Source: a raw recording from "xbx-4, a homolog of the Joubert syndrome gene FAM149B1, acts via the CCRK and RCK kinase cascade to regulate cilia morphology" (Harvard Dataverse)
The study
The authors study XBX-4, the C. elegans homolog of the Joubert syndrome protein FAM149B1, in sensory cilia. They filmed GFP-tagged XBX-4 in live wild-type worms and in mutants of dyf-18, which encodes the worm CCRK kinase.

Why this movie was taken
It is one of many recordings of amphid, phasmid and AWA cilia, collected for kymograph analysis. All deposited recordings are included, also those filed as not moving or discarded; which group this one belongs to is not stated. It shows a wild-type head, imaged at the cilia of the AWA olfactory neuron. Grey is XBX-4::GFP, from a gpa-4-derived AWA promoter (promoter and tag order inferred from the file name); dendrites and autofluorescence may also appear. Single plane, one channel (488 nm), one panel, 303 frames 0.301 s apart (0 to 90.8 s), 0.133 µm per pixel (field about 68 µm wide). No stimulus is recorded; age, immobilisation and orientation are unknown. Light smoothing, fixed contrast with gamma 0.5 (dim signal is lifted, bright spots may clip), no bleach correction. The stack was probably motion-aligned, so shifting black edges and whole-image jumps or rotations can be artefacts.

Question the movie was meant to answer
Where is XBX-4::GFP in wild-type AWA cilia, and does any of the signal move along them; if so, in which direction and how fast?

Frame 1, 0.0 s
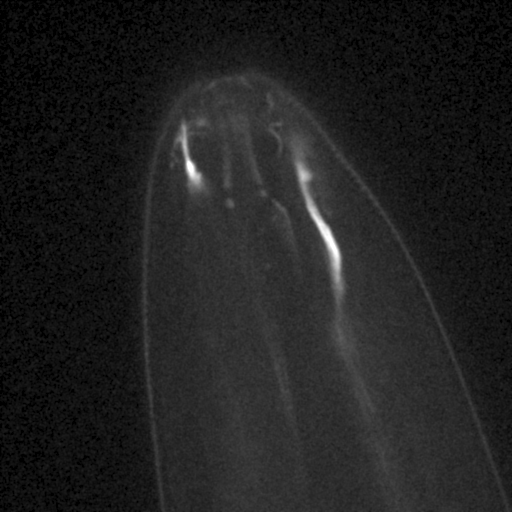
The AWA olfactory neurons detect attractive odours such as diacetyl through receptors in their cilia. Each of the two AWA neurons sends a dendrite forward to the nose. In ultrastructural studies its single cilium runs unbranched for only about 1.2 µm beyond the transition zone, then splits into as many as 80 branches wrapped by the amphid sheath cell (PMC3965213). In other cilia, kinesin-2 motors carry IFT trains and cargo toward the tip, and dynein returns them to the base. Kinases such as DYF-18/CCRK can tune this traffic, so the experiment asks where XBX-4 resides in wild-type AWA and whether any of it travels like IFT cargo.

XBX-4::GFP is already concentrated in two processes near the nose, probably the left and right AWA endings. One holds a bright, tapering stretch of about 18 µm, with a small bulge toward its nose-ward end. The other shows a thin strand running forward from a bright swelling; near its tip this strand gives off fine offshoots, one hooking back to a faint dot, as expected for a branching cilium. Dendrites behind are much dimmer, suggesting enrichment at the sensory ending. Without a base marker, I cannot place the cilium–dendrite boundary; part of the long stretch may be distal dendrite. The paired central strands are probably autofluorescent mouth lining. One frame cannot reveal transport.

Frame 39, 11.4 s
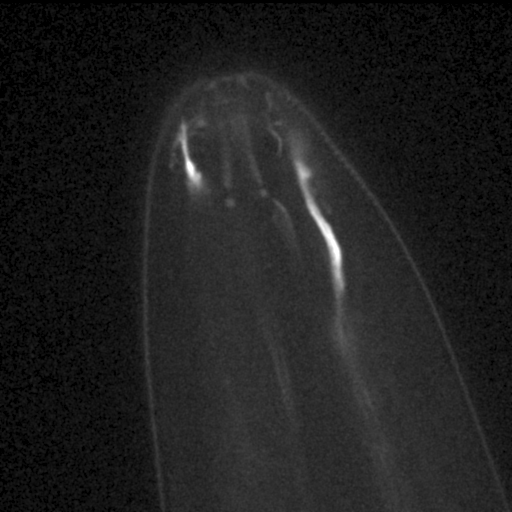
The AWA endings keep XBX-4::GFP in nearly the same distribution for 11 s, so the pool looks stably held or continuously replenished. The one clear event is mechanical: between about 3.5 and 6 s the longer process moves roughly 0.4 µm nose-ward, with its bulge and bend together. The mouth structures move less and the opposite ending hardly at all, as if the head turned by about 1° around that ending. At the same moment the bend brightens by about 15% and the part just behind it by more, while the bulge does not. XBX-4 could not plausibly accumulate there in step with the whole tissue shifting, so this stretch has probably come into better focus.

A steady profile does not rule out transport. In other C. elegans cilia, IFT trains move toward the tip at about 0.5 to 1.3 µm/s and return at about 1.1 to 1.35 µm/s (PMC3112216), so balanced traffic could leave the total unchanged. XBX-4 might instead be mostly bound to the membrane or axoneme, or diffusing. I can follow no discrete particle through the bright, crowded signal.

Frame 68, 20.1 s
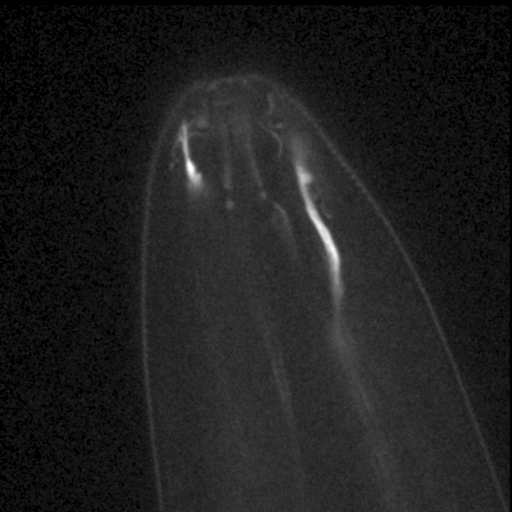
The AWA endings keep XBX-4::GFP in the same long-lived pool, with no net build-up at the nose-ward end or drainage into the dendrite. The bulge held its place until about 18.6 s, then shifted roughly half a micrometre tailward together with the bend in the process and the nearby mouth structures. That shared step fits head movement or imperfect alignment, not cargo transport. The middle stretch is also dimmer now while the opposite ending stays bright, so a local focus change explains this better than uniform bleaching, though some loss of XBX-4 is not excluded.

A fine strand running tailward beside the long process from near the bulge has become clearer, ending in a faint dot. It is probably a thin AWA branch entering the focal plane, as expected for a branched cilium, and would mean XBX-4 reaches side branches too; I cannot see it join the main process. No particle can be followed along either ending.

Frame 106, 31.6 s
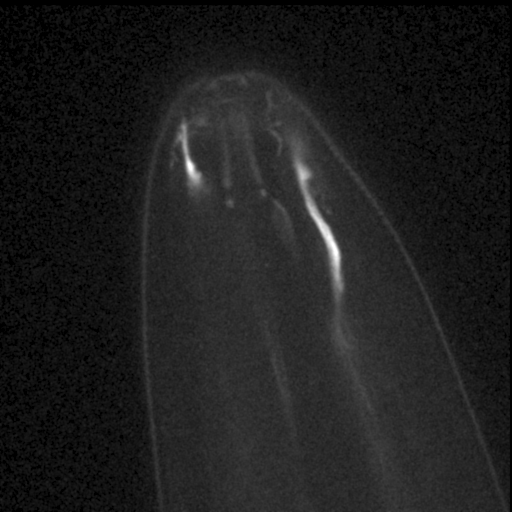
The AWA endings still hold XBX-4::GFP in a stable pool, and the only coordinated displacement looks mechanical. In the longer process, the bulge and the bend have moved back toward the nose by roughly half a micrometre, and nearby mouth structures shift the same way by a little less. This largely reverses the earlier tailward step, as expected from small head movement or imperfect alignment rather than cargo transport.

The long process has become brighter and sharper around its tailward bend and just behind it. This weakens irreversible bleaching or loss of XBX-4 as the cause of the earlier dimming and favours a focus change, although local redistribution within the process remains possible. The faint dot beside it has moved with the process, so it is probably anchored, perhaps in an AWA branch. A particle carried steadily at typical IFT speeds would have travelled several micrometres in this time. Within the bright pool, traffic remains unresolved.

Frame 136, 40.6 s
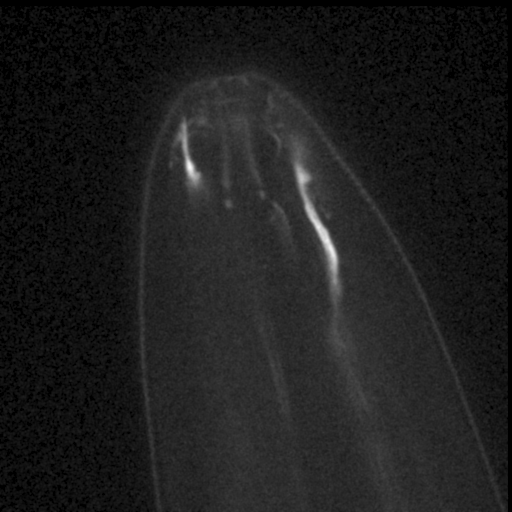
The AWA endings kept their XBX-4::GFP distribution for most of this interval, then the head turned slightly. Until about 39 s the bulge, the bend and the faint side dot of the longer process stayed almost in place. By 40.6 s all three had moved tailward together by roughly half a micrometre, the mouth structures by less than half that, and the opposite ending hardly at all. The cuticle beside the long process moved tailward too, the nose tip swung a little to one side, and the dendrites and body wall farther back swung to the other. All this fits a turn of about 1.5° around the opposite ending, so the process is carried by the head instead of sliding within it. That ending probably looks fixed because the image was aligned on it. Head-muscle activity is a likely cause.

The long process dims by about a quarter around its bend, repeating the pairing of tailward shift and dimming seen near 20 s, while its bulge keeps its brightness. A small tilt out of focus explains this better than XBX-4 leaving the ending, and alignment error alone would not do it. The opposite ending has lost about a tenth of its signal since 31.6 s, so bleaching or its own focus change may contribute. No particle travels independently of the tissue.

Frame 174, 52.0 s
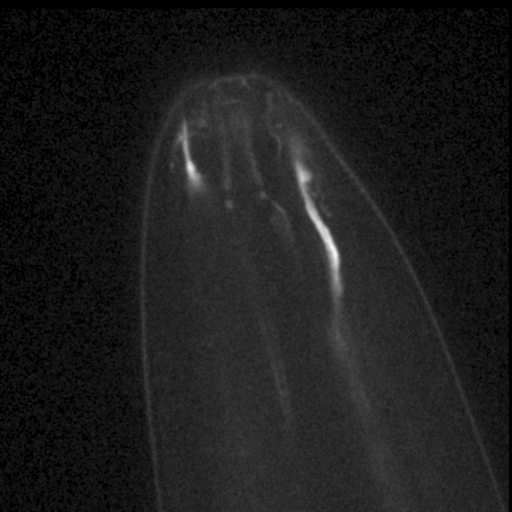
The AWA endings keep XBX-4::GFP in the same places while the head turns about halfway back. The bulge of the longer process drifts slightly farther tailward until about 43 s. It then springs nose-ward by roughly 0.3 µm by about 47 s and holds that position to 52 s, still a few tenths of a micrometre behind where it lay before the last turn. The bend and the neighbouring body wall reverse part of their sideways swing at the same time. This fits an elastic return that is incomplete, perhaps with some alignment error.

As the tissue returns, the bend regains about half of the brightness it had lost, again as expected if it tilts back toward focus. The fine side strand becomes clearer from about 46 s, linking the area below the bulge to the faint dot, which keeps its place along the process. The opposite swelling loses its small hook, and that ending keeps fading slowly. These unequal changes suggest tilt through the focal plane on top of bleaching, although XBX-4 entering the side strand cannot be excluded. The stationary dot is more likely an anchored patch or a branch end than travelling cargo. I still cannot follow a particle within the main pool.

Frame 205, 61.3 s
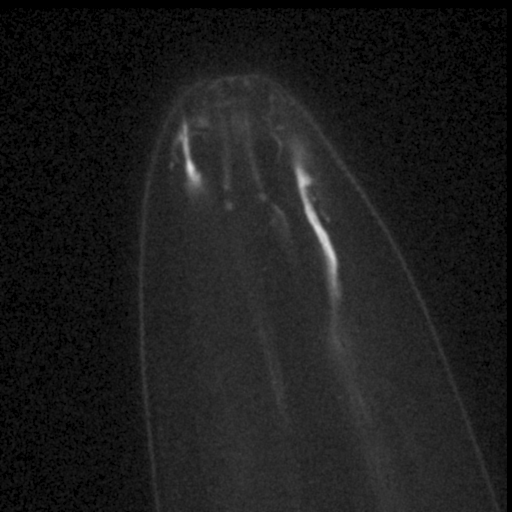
The AWA endings keep XBX-4::GFP in place until about 60 s, when the head turns again. By 61.3 s the bulge, bend and side dot of the longer process have all moved tailward by roughly 0.3 to 0.45 µm and are still moving. The mouth structures move less, the rear body wall swings sideways and the opposite ending stays almost fixed, so the whole front of the head is again rotating by a degree or more around that ending. This is the third such tailward step, about 20 s apart: too few to call a rhythm, and too closely spaced to fit the usual defecation cycle of about 45–50 s.

The bend dims by more than a quarter as it shifts, while the bulge brightens by about a tenth. Such opposite changes along one process within a second or so point to tilt through the focal plane instead of XBX-4 leaving the ending. The side strand now looks beaded, with a second faint spot between bulge and end dot. Both spots keep their places along the process, favouring anchored patches or branch varicosities over travelling cargo. Transport inside the main pool stays unresolved.

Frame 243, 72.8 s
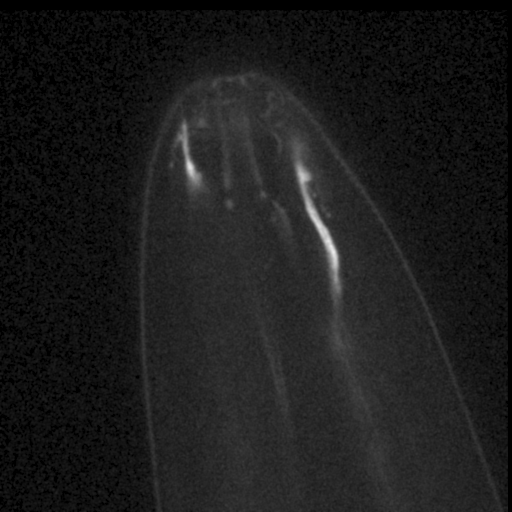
The AWA endings hold the same XBX-4::GFP pool while the head completes its turn and unwinds. The bulge, bend and both side spots of the longer process drift about another 0.4 µm tailward until about 64 s. They then move nose-ward together between roughly 65 and 70 s, the bulge ending about half a micrometre ahead of its 61 s position. At its peak this is the largest turn so far, about 2°. The mouth structures follow by less because they lie closer to the opposite ending, around which the head rotates.

The bend regains about half of its lost brightness with this return, as it did near 25 s. This further recovery strengthens the case for tilt through focus over lasting XBX-4 loss or bleaching as the main cause of the sudden dimming.

The two side spots remain about 3 µm apart although their linking strand fades, so they are probably anchored patches or varicosities on one branch. At typical IFT speeds, a particle would have crossed that gap within seconds. No cargo can be followed in the main pool, so transport there remains unresolved.

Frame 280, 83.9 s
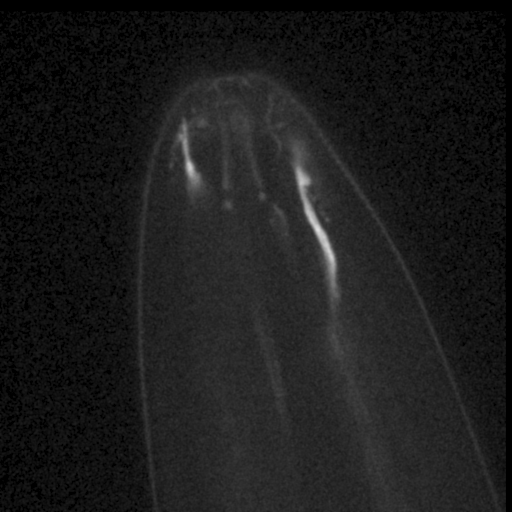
The AWA endings hold their XBX-4::GFP pool unchanged until about 82 s, then the head makes a fourth tailward turn. By 83.9 s the bulge, bend and outer side dot of the longer process have all moved back by roughly half a micrometre, while the mouth structures move less, the body wall swings sideways and the opposite ending stays almost fixed. Cargo transport would not carry the whole process with its landmarks, so a turn of about 1.5° around that ending remains the best explanation.

The four turns began about 20–22 s apart, so some recurrence looks plausible. Their cause is unknown; weak periodic muscle activity is one possibility.

The bend again dims by about a quarter with the shift, and the side spot nearer the bulge almost disappears, probably through loss of focus. Before the step, both spots kept their places for about 9 s, supporting anchored XBX-4. Between bulge and bend, one faint streak around 77 s runs tailward at about 1.2 µm/s, a speed that would suit dynein-driven return, but it barely rises above the noise. I would not count it as transport.

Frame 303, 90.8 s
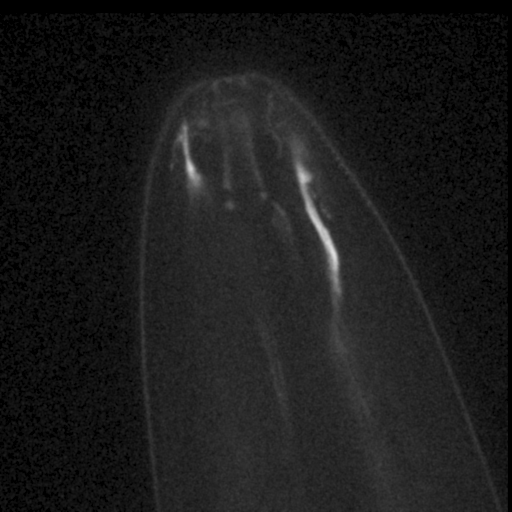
The AWA endings finish the recording with their XBX-4::GFP pool in place, while the head turns part of the way back. From about 86 to 89 s, the bulge of the longer process moves nose-ward by roughly 0.4 µm, and its bend swings back sideways with the body wall. The bend brightens again, another recovery after dimming, so tilt through focus still explains the sudden dimming better than lasting XBX-4 loss.

The side strand returns as a faint, broken line, and its end dot stretches into a short streak. The dot moves with the bulge by about the same amount, as expected for anchored XBX-4 on a branch carried by the head.

Over 91 s, XBX-4 stays enriched in both AWA endings and much dimmer in the dendrites. The opposite ending has lost about two fifths of its signal and the bend about a third, but the bulge only about a tenth; general tissue signal fell by a quarter. Bleaching therefore explains part of the fading and focus probably much of the rest. With tissue motion removed, neither ending shows a reproducible directed stream. Sparse, very dim or dense, unbroken traffic could still be hidden in the bright pool.

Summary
AWA neurons detect attractive odours through cilia at their dendrite endings near the nose. In this wild-type head, XBX-4::GFP is concentrated in two processes, probably the left and right AWA endings, and is much dimmer in the dendrites behind. This pattern holds from 0 to 90.8 s: the longer process keeps its bulge, bright middle stretch and tailward fade, and the opposite one keeps its swelling and its thin forward strand with fine side branches. The pool is therefore either stably held or continuously replenished.

The coordinated movements are mechanical. Starting near 19, 39, 60 and 82 s, the front of the head turns by about 1.5–2° around the opposite ending, carrying the longer process tailward by roughly half a micrometre, and by up to about 0.9 µm near 64 s. Each turn reverses at least partly within about 6–10 s, and a similar return occurs at 3.5–6 s. The bend dims by a fifth to a quarter or slightly more with each turn and partly recovers, while the bulge holds or gains brightness, which fits focus changes. By the end the opposite ending is about two fifths dimmer, the bend about a third and general tissue about a quarter, so gradual bleaching contributes and slow loss of XBX-4 is not excluded.

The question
The movie answers the question partly. XBX-4::GFP is enriched in the sensory endings of wild-type AWA, as the 0.0, 52.0 and 90.8 s frames show. Without a base or membrane marker, I cannot say how much of the roughly 18 µm stretch is cilium and how much is distal dendrite. In ultrastructural work the AWA cilium is unbranched for only about 1.2 µm beyond its transition zone (PMC3965213), so the long stretch is unlikely to be one unbranched ciliary shaft.

I saw no particle that clearly moves independently of the tissue, so I can give no direction or speed. With tissue motion removed, kymographs of the quiet periods show no reproducible stream in either ending. A steady nose-ward series of spots at 0.7 µm/s, each adding about 3% to the local signal, would have stood out in the stretch between bulge and bend; the opposite ending was somewhat less sensitive. One faint tailward streak near 77 s, at about 1.2 µm/s, barely exceeds noise. The side spots keep their places (72.8 s), which argues against steady transport of those spots only. The movie thus shows no convincing IFT-like movement, but it cannot exclude sparse, very dim or dense, unbroken traffic.

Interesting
1. Both endings are brightest toward their tailward part, with dimmer signal toward the nose. XBX-4 could be concentrated near the ciliary base or in a proximal compartment. The unevenness is clear, but its meaning is uncertain because thickness and focus also matter. Co-imaging with transition-zone and membrane markers in z-stacks would test this.

2. A faint strand beside the longer process carries two spots about 3 µm apart, clearest at 72.8 s. The opposite ending bears a similar strand, hooking back from its forward part to a dot. The likeness makes AWA branches with anchored XBX-4 patches or varicosities the best guess. I am fairly confident that the spots stay put, but less sure of their identity. A membrane marker would show the branches, and photobleaching a spot would test whether its XBX-4 exchanges.

3. The head turns recur about every 20–22 s here. Other recordings of this collection show similar small turns at irregular times, some 45 s apart in another wild type, so a fixed instrument period is unlikely and weak muscle activity more so. Four events do not establish a rhythm. Raw, unaligned recordings of paralysed and unparalysed worms, ideally with muscle calcium imaging, would separate these explanations.

